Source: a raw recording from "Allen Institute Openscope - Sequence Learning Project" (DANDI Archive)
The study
Head-fixed mice on a running wheel passively watch three 2 s greyscale natural movie clips (A, B, C) while two-photon microscopy images four visual cortical areas at two depths each. Sessions with clips and grey screen in random order come before and after training sessions (A-B-C repeated for 50 min, then 20 min of random order). The collection was made to ask whether cortical neurons come to predict a learned sequence, and whether this is common to several areas.

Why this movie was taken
One of many recordings, not chosen for its content. Awake male mouse 703100 (136 days; Cux2-CreERT2;Camk2a-tTA;Ai93), one earlier training session on record, 50 min into this one. Posteromedial visual cortex (PM), 274 µm deep; GCaMP6f in upper-layer excitatory neurons brightens when a cell fires. Left: fluorescence. Right: dF/F against each pixel's median in the clip (0 to +82%), smoothed more; flickering speckle is noise. 161 frames over 59.58 s (about 0.37 s apart), each averaging 4 raw frames; 1.17 µm pixels; motion-corrected by the authors. Clips follow A-B-C until random order, including grey, begins at 26.9 s; grey starts at 30.9, 38.9 and 40.9 s. The mouse runs throughout (3 s means 8-22 cm/s).

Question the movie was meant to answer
Which cells change fluorescence, when, and does activity relate to the clips, the grey screen, the change of order or running?

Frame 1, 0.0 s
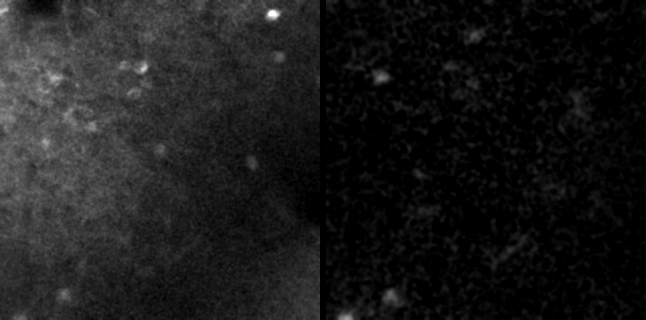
These are excitatory neurons of posteromedial visual cortex, a higher visual area that receives input from primary visual cortex and also, from other work, carries running and navigation signals. When a neuron spikes, calcium enters through voltage-gated channels and binds GCaMP6f. The rise takes tens to hundreds of milliseconds and the decay several hundred, so a burst outlasts its spikes, and neighbouring dendrites and axons add a diffuse neuropil glow. The recording can test whether cells follow particular clips, the learned A-B-C order, its break at 26.9 s, or grey screen; continuous running keeps the cortex aroused but gives no stationary comparison.

At the start, activity is sparse. Two cells near the lower-left edge and one in the upper-left cluster stand above their own medians, so they have probably fired within the last second or so. A faint oblique streak in the lower middle may be an active dendrite or axon. Several somata are rings, as expected when GCaMP stays out of the nucleus. The brightest soma, near the upper-right edge, shows no dF/F rise: it is near its usual level, perhaps from high expression or steady calcium. Uneven baseline glow probably reflects expression and overlying vessels, and one frame cannot tie any cell to a clip.

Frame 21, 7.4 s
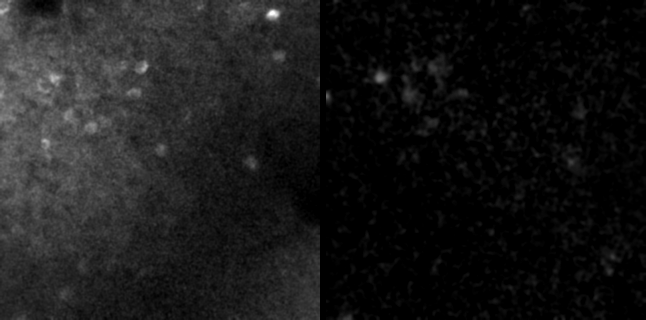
Activity passes between a few neurons at a time, the sparse firing common in upper-layer cortex. The second lower-left neuron peaks near 1.1 s and then declines over several seconds, suggesting continued weak firing rather than GCaMP decay alone. Thin processes at the upper edge stay lit from 0.4 to 1.9 s, probably dendrites or axons of cells outside the field. Another upper-left cell fires at 3.4-4.1 s, and by 4.8 s the population is nearly silent although the mouse is running at its fastest so far (mean 22 cm/s), so running alone does not hold these cells active.

The upper-left neuron raised at 0.0-0.4 s falls back by 1.1 s, fires again at 1.5-1.9 s, and gives its strongest burst so far at 6.0-6.3 s. The first and third events come 1.2-1.6 s into clip B, one A-B-C cycle apart, but the second falls in clip C, so any preference is loose. A small lower-right soma fires with it at 6.3 s, 1.5 s into clip B, after only a hint of signal at the same moment of the previous B. The other lower-left neuron does not clearly repeat by 7.4 s, so not every response recurs each cycle.

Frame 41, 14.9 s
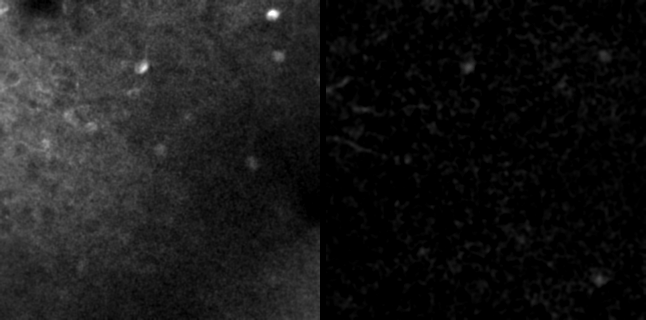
One neuron in the upper middle of the field dominates this interval with the strongest firing so far, and it fires twice. It is quiet at 8.6 s, rising by 9.3 s, and at 9.7 s calcium floods its soma and a branching arbor reaching about 100 µm across, probably because a train of spikes back-propagated and opened dendritic calcium channels. By 10.1 s only two proximal dendrites remain lit, as expected if thin processes clear calcium faster. At 11.5 s the arbor fills again from near darkness, so a second burst arrived before the soma had recovered, and the general neuropil signal rises by about a tenth with it. The soma exceeds the display range to about 12.7 s, hiding its true peaks, and a weak residue remains at 14.9 s.

The first burst starts about 0.5 s into clip A (onset 8.8 s) and the second about 0.7 s into clip B (10.8 s), so one clip alone does not explain them. The upper-left neuron shows no clear response around 12.3 s, weakening its suggested 6 s rhythm. The lower-right soma gives a weak signal then, again 1.5 s into clip B, and a central neuron fires at 12.7 s as B ends. Fine processes light up near the left edge at 14.9 s without an obvious parent soma, probably dendrites or axons of out-of-plane cells.

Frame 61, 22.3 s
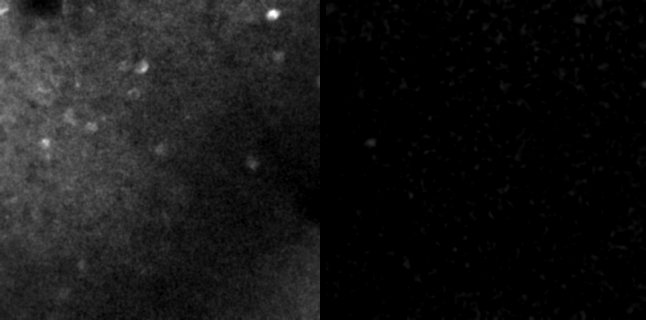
Different neurons take brief turns firing, and some now repeat. Near the left edge, in the lower half, a soma fires by 15.6 s and peaks at 16.0 s, its calcium extending into a thin process. It is back near baseline by 17.5 s and fires again, more weakly, at 20.9 s. Both events fall in clip A (14.8 and 20.8 s), but the first begins about 0.8 s in and the second at the clip's very start. They are therefore not locked to the same moment of the movie, which makes clip tuning a weak reading. The upper-middle neuron's bursts have no equally strong counterpart here, which weakens its case too.

A small lower-right neuron is the steadier candidate. It fires at 17.9-18.6 s, peaking 1.4 s into clip B, the moment at which it fired at 6.3 s and weakly at 12.3 s. Such timing fits drive from one moment of the clip, or from its place in the cycle. Two sites at the right edge light sharply at 19.0 s, just after clip C begins. A central neuron follows by 19.7-20.1 s, next to the one active at 12.7 s, and a fine process lies in line with it, probably its dendrite. Thicker processes at the upper edge light simultaneously; they look like those of 0.4-1.9 s. By 22.3 s activity is sparse again despite continued running and clips.

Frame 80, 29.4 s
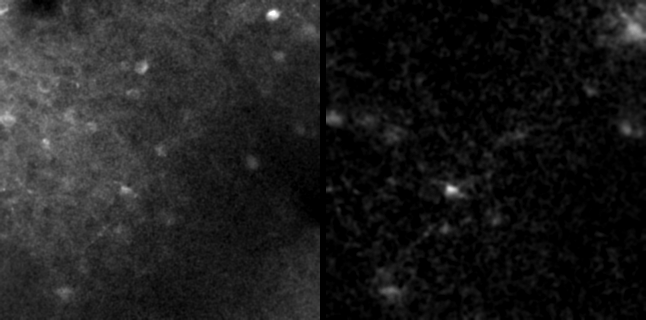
Firing stays sparse through the last ordered clips, then spreads moderately after the order breaks. A neuron just below the field's centre is active at 23.5 s, bursts harder by 24.6 s and retains only residual calcium at 26.1 s. This falls in clip B (22.9-24.9 s), and the same cell fired late in the B at 10.8 s but not in the B between, so any tuning is unreliable. The lower-right neuron is weakly active at 24.2-24.6 s, again about 1.5 s into B, its fourth clear such response in a row. Two upper-left neighbours brighten only briefly at 23.5 s.

At 26.9 s clip C repeats where A was due, with no immediate population surge. A neuron beside the brightest soma peaks at 27.6 s, but it was already firing at 26.4 s, so the break did not start it. An upper-left soma near the upper edge fires at 27.6-27.9 s, about 0.7 s into the unexpected clip. By 29.4 s several separated cells are active together, including a left-of-centre soma with short processes, a lower-left neuron already rising at 28.3 s, and cells near both side edges. A diffuse upper-right glow probably mixes an out-of-focus soma with neuropil. This comes 0.5 s into clip A, before any grey, so shared visual drive, a response to unexpected order or a state fluctuation could each explain it.

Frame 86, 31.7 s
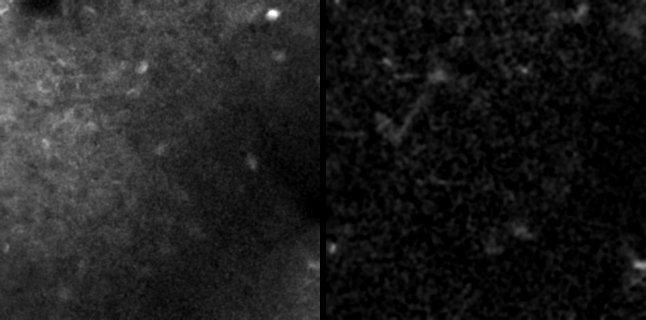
The rise of 29.4 s ends before grey begins, and a larger, more diffuse one follows grey itself. By 29.8 s thin processes above the left-of-centre soma light up, probably dendrites carrying back-propagated spikes, while a lower-middle neuron brightens. Soma and processes have nearly faded by 30.5 s, while the lower-middle neuron keeps a weak signal to 31.3 s.

Grey starts at 30.9 s. Few somata respond, but by 31.3 s the whole field is about a tenth brighter than at 30.5 s, on both sides, and it stays so at 31.7 s. The steadily bright soma does not change, so this is probably calcium in the neuropil, the summed activity of many dendrites and axons. It fits a broad response to the clip's end, though a change of state could coincide. Two neighbouring somata beside the brightest one, both faintly raised at 30.9 s, fire together at 31.3 s and fall by 31.7 s. One is the cell that was active from 26.4 s; the other had stayed nearly silent. Their first signal is so close to grey onset that it cannot be placed before or after it. A small left-edge structure follows the same course, and another lights at the right edge by 31.7 s.

The V-shaped processes at upper left could be active dendrites; a small shift in depth during running is not excluded.

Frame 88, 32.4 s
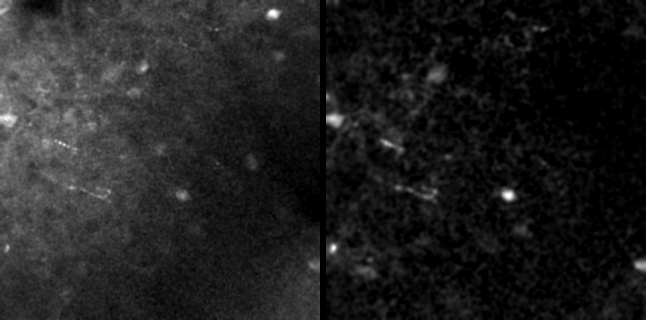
Neurons and neuropil stay active during the grey screen, so PM does not need a movie clip on screen to be active. The field-wide signal that rose just after grey began peaks at 32.0-32.4 s, about a tenth above its usual level. A soma just below the field's centre goes from baseline at 31.7 s to strongly bright by 32.0 s, about 1 s into grey, and holds that calcium at 32.4 s. It is the cell that burst in clip B at 24.6 s, so it is not driven by that clip alone. An upper-left soma also brightens, while a right-edge structure stays raised throughout. The delay argues against a simple immediate response to the clip ending; a late grey response, internal activity or a running-related input remain possible.

By 32.4 s a soma at the left edge lights up together with fine processes. One is a row of beads and another makes a hairpin turn, suggesting axons with boutons, although thin dendrites can also look beaded. Their shared timing could reflect one cell or common drive. The V-shaped processes fade by 32.0 s, and a lower-left structure dims and returns. A small movement in depth could help bring such thin processes into view, but the steadily bright somata do not change.

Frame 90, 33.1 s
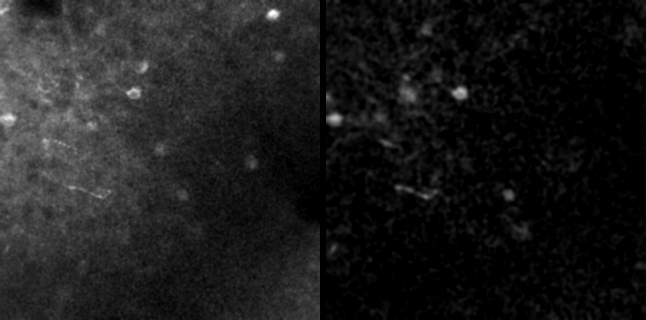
Activity turns over as grey gives way to clip C at 32.9 s: neurons that fired during grey lose calcium while another upper-left soma switches on. The left-edge soma fires harder by 32.8 s, beyond the display range, and is already falling at 33.1 s. The neuron just below centre has been decaying since 32.4 s, as expected when a short burst stops and calcium is pumped out. The field-wide neuropil signal falls too, although it stays above its usual level.

The new soma is near baseline at 32.8 s and a bright ring at 33.1 s, about 0.2 s after the clip appears, so this may be a fast onset response. The blurrier upper-left soma that rises with it could share that drive, but one event does not establish this.

The beaded process and the hairpin fade together, while the lower-left structure drops abruptly. The hairpin's loss of one limb and a neighbour's change of outline allow for a small movement in depth, but steadily bright somata keep their level. The size of the new response is therefore probably mostly calcium.

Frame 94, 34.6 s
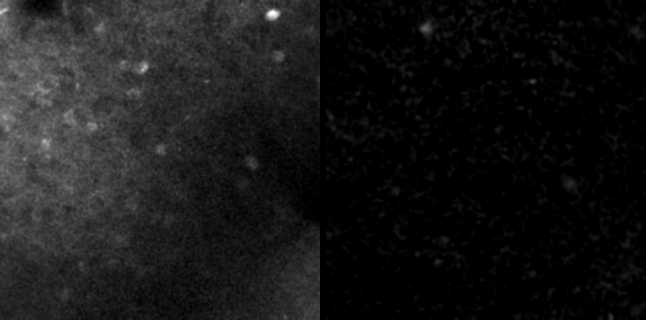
PM briefly recruits another neuron early in clip C, then falls almost silent. A soma near the upper edge, only faintly raised at 33.1 s, exceeds the display range by 33.5 s, about 0.6 s after the clip's onset. The same soma fired at 27.6-27.9 s, about 0.7 s into the previous presentation of C. Two responses at the same moment of the same clip make it a candidate for clip drive, although it was silent in the C clips of the ordered sequence, so context or chance may matter. Fine processes above and below it light at the same time, probably dendrites invaded by back-propagating spikes. They are gone by 33.9 s, while somatic calcium fades through 34.6 s, consistent with a short burst and faster clearance in thin processes.

The ring-shaped soma keeps only a weak signal by 33.5 s, so its response was brief. The left-edge soma stays bright until 33.5 s, then drops, and the hairpin fades by 34.3 s. Right of centre, a soma responds weakly at 33.9-34.3 s. The quiet at 34.6 s, with the mouse running at about 22 cm/s, again shows that running alone does not sustain firing here.

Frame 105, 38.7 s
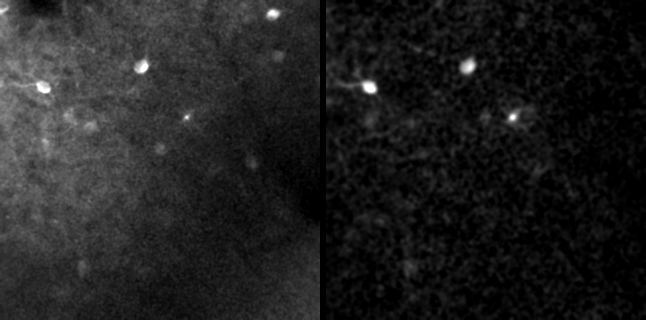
After more than a second of near-silence, PM recruits a few neurons strongly within one presentation of clip A (36.9-38.9 s). A lower-middle soma fires weakly at 35.4 s and is dark by 36.1 s. By 37.2 s an upper-middle neuron is rising, and at 37.6 s calcium exceeds the display range in its soma and fills branching dendrites above and a thinner process below. The branches are already fading by 38.0 s and gone by 38.7 s while the soma stays bright, the same order of clearance as after 9.7 s. This is the neuron of that earlier burst, and both began 0.3-0.5 s into clip A. That supports clip drive, but it ignored the A clips in between and also burst in B at 11.5 s, so the drive is unreliable.

Beside the brightest soma, the second of the two neurons that fired at 31.3 s rises at 37.2-37.6 s, its second response soon after a stimulus change, but it skips others. By 38.7 s an upper-left soma with a process and a compact spot near the centre, perhaps a dendrite in cross-section, have switched on. Both probably began before grey (38.9 s), so its onset did not trigger them. The whole field is about 10% brighter at 38.7 s, probably neuropil activity, since the steadily bright soma does not change.

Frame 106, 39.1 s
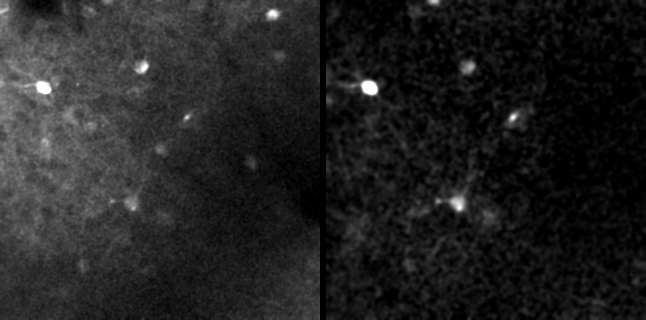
As grey replaces the clip at 38.9 s, PM's firing shifts to other neurons rather than stopping. A soma below and left of the field's centre goes from baseline at 38.7 s to bright at 39.1 s. Calcium also fills a short process with a swelling on its left and a fainter one slanting up and right, probably dendrites invaded by back-propagating spikes. A soma cut off by the upper edge switches on too, and a blurred neighbour rises weakly. A fast response to the clip's end is possible, but only about 0.2 s of grey has passed, so firing could have begun just before it.

The upper-left soma brightens further and its process stays lit, so its spiking, begun during the clip, probably continued up to or past the change. The upper-middle neuron is only clearing calcium. The central spot has stretched into a short streak, which fits an oblique process better than a simple cross-section, though slight movement in depth could contribute.

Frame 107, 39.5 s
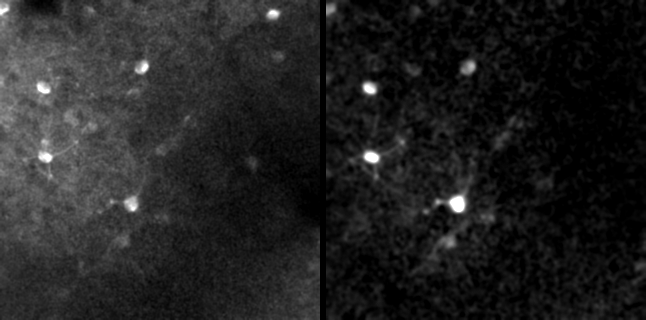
PM recruits another neuron strongly about 0.6 s into grey, so loss of the clip still has not quieted the population. A soma toward the left edge, at baseline at 39.1 s, now exceeds the display range. Calcium also fills thin processes running up to the right and downward, probably dendrites invaded by back-propagating spikes. Unlike the cells already rising near 38.9 s, it almost certainly began firing after grey appeared, fitting a delayed response to the clip's end, though internal or running-related drive could do the same.

The soma below and left of centre brightens further, and a second swelling appears along its left process, so its firing probably continued into grey. A blurred soma below it rises weakly. The upper-left soma dims and its process disappears first, suggesting its burst is ending. The central streak fades sharply and the upper-edge soma vanishes; slight tissue movement may add to calcium clearance there.

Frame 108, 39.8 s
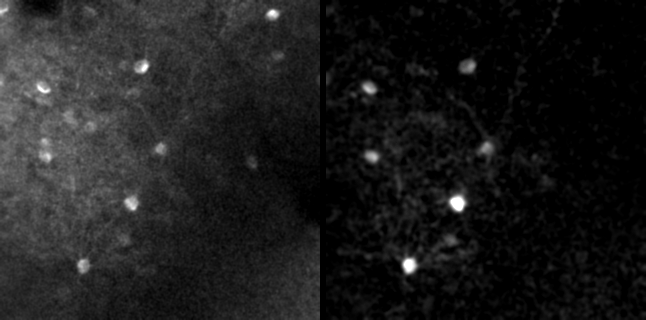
PM stays active about 0.9 s into grey, but the set of bright cells has changed again. A lower-left soma, near its resting level at 39.5 s, is now strongly bright with thin processes fanning from it. Its faint resting soma was already visible at 39.1 s, so this is mainly a new burst, although a slight dip at 39.5 s allows a small focus shift. The oblique process seen at 39.5 s beside the blurred soma led toward this spot. It may be this neuron's dendrite, active slightly before the soma.

A central soma, visible at rest for most of the recording, also brightens where the streak's lower end lay, so the earlier spot and streak may have been part of this neuron rather than a separate process. One process rises to its upper left, and a fine beaded one, perhaps an axon, runs toward the upper edge.

The left-edge soma drops sharply and loses its processes, suggesting a short burst. The soma below and left of centre stays bright while its processes vanish, as expected from fast dendritic clearance. The upper-left soma is a crescent again, which is its resting shape: GCaMP is excluded from the nucleus, and the crescent shows once the strongest calcium signal fades. The neuropil signal, highest at 39.5 s, is falling.

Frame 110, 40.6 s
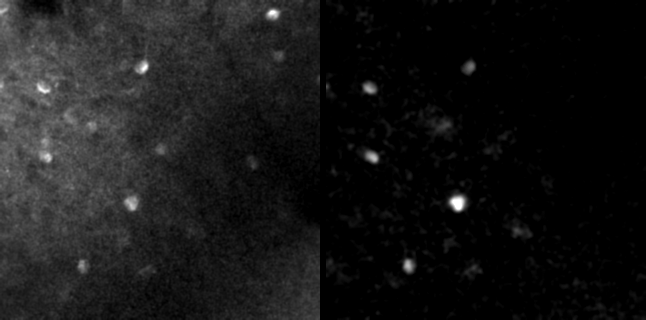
PM's activity winds down late in the grey period: neurons already recruited mostly clear calcium and no new soma fires strongly. The central neuron loses both its rising process and the beaded one by 40.2 s, then its soma fades nearly to baseline by 40.6 s. The lower-left neuron's fan of dendrites is also mostly gone by 40.2 s while its soma still exceeds the display range, and the soma falls at 40.6 s, consistent with a burst that has stopped.

The soma below and left of centre stays beyond the display range about 1.5 s after it switched on, so probably fired repeatedly, though saturation hides any decline. The left-edge and upper-left somata hold intermediate signals, while the upper-middle neuron decays slowly.

The diffuse signal between cells falls by about a sixth within 1.1 s of its peak at 39.5 s and undershoots its usual level. The steadily bright soma does not dim, so shared neuropil activity has probably subsided below average. A few somata thus hold calcium while the surrounding network is unusually quiet. Faint blurred patches remain near noise.

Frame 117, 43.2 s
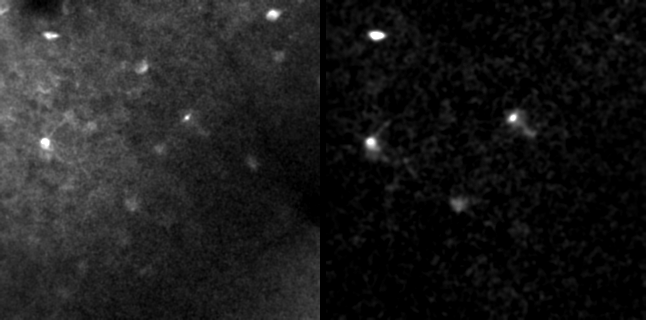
PM stays active through the second grey period in a row and recruits new cells around the return of clip C at 42.9 s. The beaded process and hairpin light together again, appearing by 41.0 s, peaking at 41.3 s and fading through 42.1 s. Both joint events fall in grey, which fits one shared axon or common drive. The left-edge soma is dark this time, so it is unlikely to be their source. Several somata drop abruptly as the processes appear, so a small focus shift may contribute, although the steadily bright somata do not change.

A lower-middle soma responds briefly at 41.3 s, a lower-left one at 42.1 s, and the one below and left of centre clears calcium slowly after its long firing.

A compact spot right of and above centre, perhaps a thick dendrite, and a top-left soma are both weakly raised at 42.5 s and strong by 42.8 s, when the soma briefly fills a long, thin process. Both begin before the clip, so internal activity or late grey drive is more likely than a response to its onset. By 43.2 s a left-side soma with two fine processes switches on from baseline, 0.3 s into C, the best candidate for a clip-onset response.

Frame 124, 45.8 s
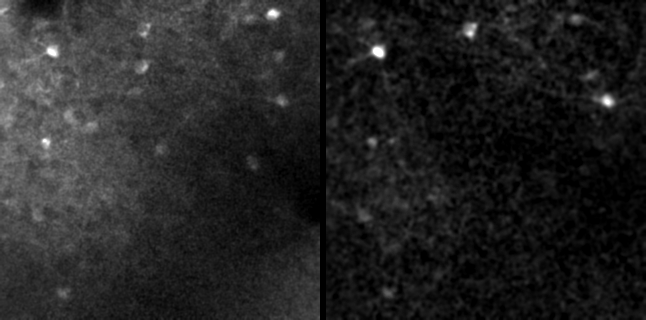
PM moves through two sets of active neurons around the change to clip B at 44.9 s, and the second brings the strongest field-wide activity so far. The cells active at 43.2 s shut down first: the left-side soma has dropped sharply by 43.9 s. It stays near baseline just after 44.9 s, so a response to any clip onset is less likely, though clip-specific drive remains possible.

At the upper edge, a third neuron near the brightest soma rises at 43.6 s and exceeds the display range at 43.9 s, then has nearly faded by 44.7 s. It lies about 15 µm from the two neurons that responded near earlier changes, so it does not add to their record. An upper-left soma with a short process is already bright at 44.7 s, so the coming change did not trigger it.

After the change, a soma near the lower-left corner peaks at 45.1 s. By 45.4 s another upper-left neuron and one near the right edge are rising. Both strengthen by 45.8 s with calcium in thin, probably dendritic, processes, as an upper-middle soma joins. At 45.8 s fluorescence across the whole field, left and right, is about 15% above its usual level. The steadily bright soma does not change, so neuropil activity is the likelier source. A surge 0.9 s into B fits shared clip drive better than a response to the switch, but a change of state could produce it.

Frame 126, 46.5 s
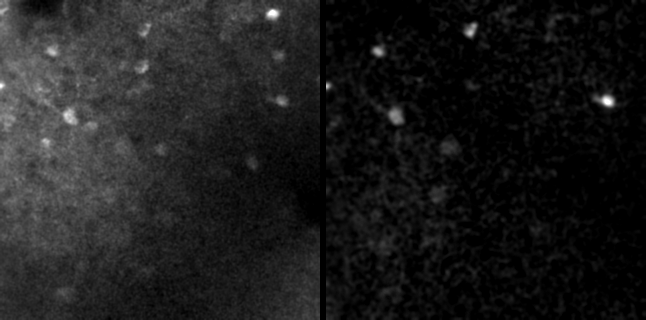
PM hands activity on within the presumed clip (44.9-46.9 s): some neurons end their bursts as another begins, about 1.2 s after the expected onset and before the next change. This timing fits drive from a particular moment in the movie better than a response to a switch, although internal or running-related input remains possible.

The newly active neuron is a left-of-centre soma, near baseline at 45.8 s. At 46.2 s calcium fills it and a process running up and to the left, probably a dendrite invaded by back-propagating spikes. By 46.5 s the process has faded while the soma is slightly brighter. A small structure at the left edge also switches on.

The upper-left neuron loses its process first, then dims steadily. The upper-middle soma peaks at 46.2 s and falls, so its burst was probably brief. The right-edge soma stays beyond the display range, suggesting continued firing, though saturation could hide decay. Two blurred, weak patches near the active soma may be out-of-focus cells or slight movement in depth.

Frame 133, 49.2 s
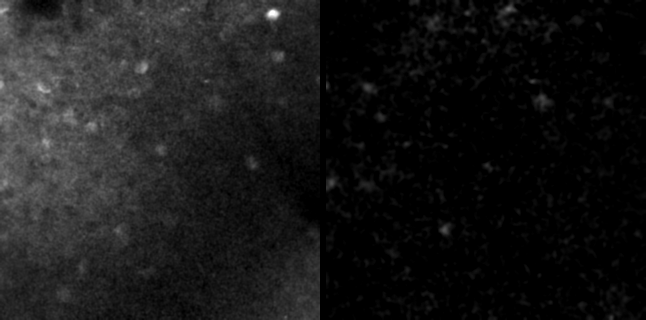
PM winds down from its response in clip B, fires briefly in two cells just after the change to clip C at 46.9 s, then falls nearly quiet. The upper-left and upper-middle neurons have mostly lost their signal by 46.9 s and the left-of-centre soma by 47.3 s. The right-edge neuron stays bright to 47.3 s and then fades, so its calcium outlasts the change, whether from continued firing or slow clearance.

One neuron beside the brightest soma, at most faintly raised at 46.9 s, is strongly bright at 47.3-47.7 s and weak by 48.4 s. It is the cell that fired at 31.3 and 37.6 s and weakly at 45.4-45.8 s, so this is its fourth response within a second of a stimulus change, each to a different change. It was nearly silent while the order was fixed. That pattern could signal transitions or unexpected ones, but it still skips many. A small left-side soma also peaks at 47.3 s. It switched on at 43.2 s too, so both events come 0.3-0.4 s into clip C, which suggests clip-specific drive.

By 48.4-49.2 s only weak activity remains: a lower-middle soma, a left-edge structure peaking at 48.8 s, and a blurred, probably out-of-focus cell right of centre. Running continues, so arousal alone still does not sustain firing.

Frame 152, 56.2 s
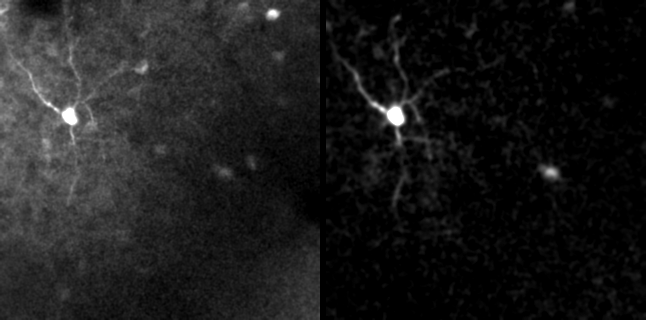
PM fires a few neurons at a time through mostly quiet stretches, then one upper-left cell produces an extensive burst. A soma near the lower edge saturates at 50.6 s, late in clip B and probably before C begins at 50.9 s, so that change did not trigger it; it is dark by 54.4 s. The compact spot near the centre, probably the one active at 42.8 s, returns at 52.1-52.9 s.

The neuron beside the brightest soma fires at 49.5 s, 51.8 s and 54.7-55.1 s. The first two follow changes by 0.6 and 0.9 s, and the signal at 50.3 s is only decay. The third is already strong in the frame just before B (54.9 s), so it may not be a response to it. Otherwise the field is at its dimmest at 55.1 s.

By 56.2 s calcium fills the left-of-centre neuron of 46.2 s, here called upper-left, and much of its arbor, about 90 µm across and second only to the upper-middle burst of 9.7 s. A long spike train invading basal dendrites would do this; local dendritic spikes could add. The same cell fired 1.3 s into clip B at 46.2 s and does so again here. The upper-left and upper-middle somata active at 45.8 s also rejoin, more weakly, at 55.9 s. This partial return of a group suggests drive from that moment of B, although the large neuron was silent in the B at 48.9 s. A right-of-centre soma also joins strongly.

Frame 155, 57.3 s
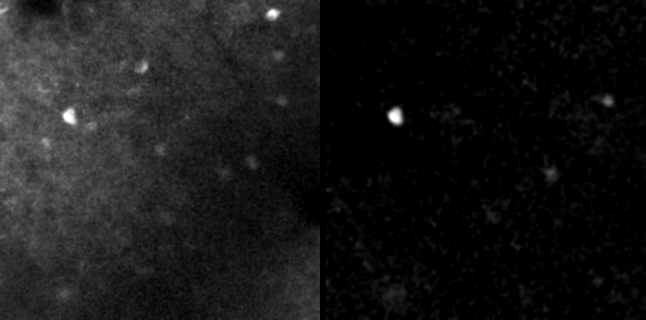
The upper-left neuron's long burst is ending, and it clears calcium from its branches before its cell body. The arbor is already dimmer at 56.6 s, when a fine side branch of the lower dendrite has largely gone. By 57.0 s only stubs next to the soma remain, and by 57.3 s none. Thin branches have more membrane per volume, so pumps empty them faster, while the thicker stubs and soma lag. The soma exceeds the display range to 57.0 s and has only begun to dim at 57.3 s. The arbor drops abruptly after 56.6 s, so slight movement in depth may add to clearance, although the soma stays sharp.

Dendritic decline begins before the clip change expected at 56.9 s, so that change probably did not end the burst. The right-of-centre soma also fades steadily. A right-edge soma rises weakly at 57.3 s, about 0.4 s after the expected change, but hints of signal at 56.6 s make a clip-onset response doubtful.

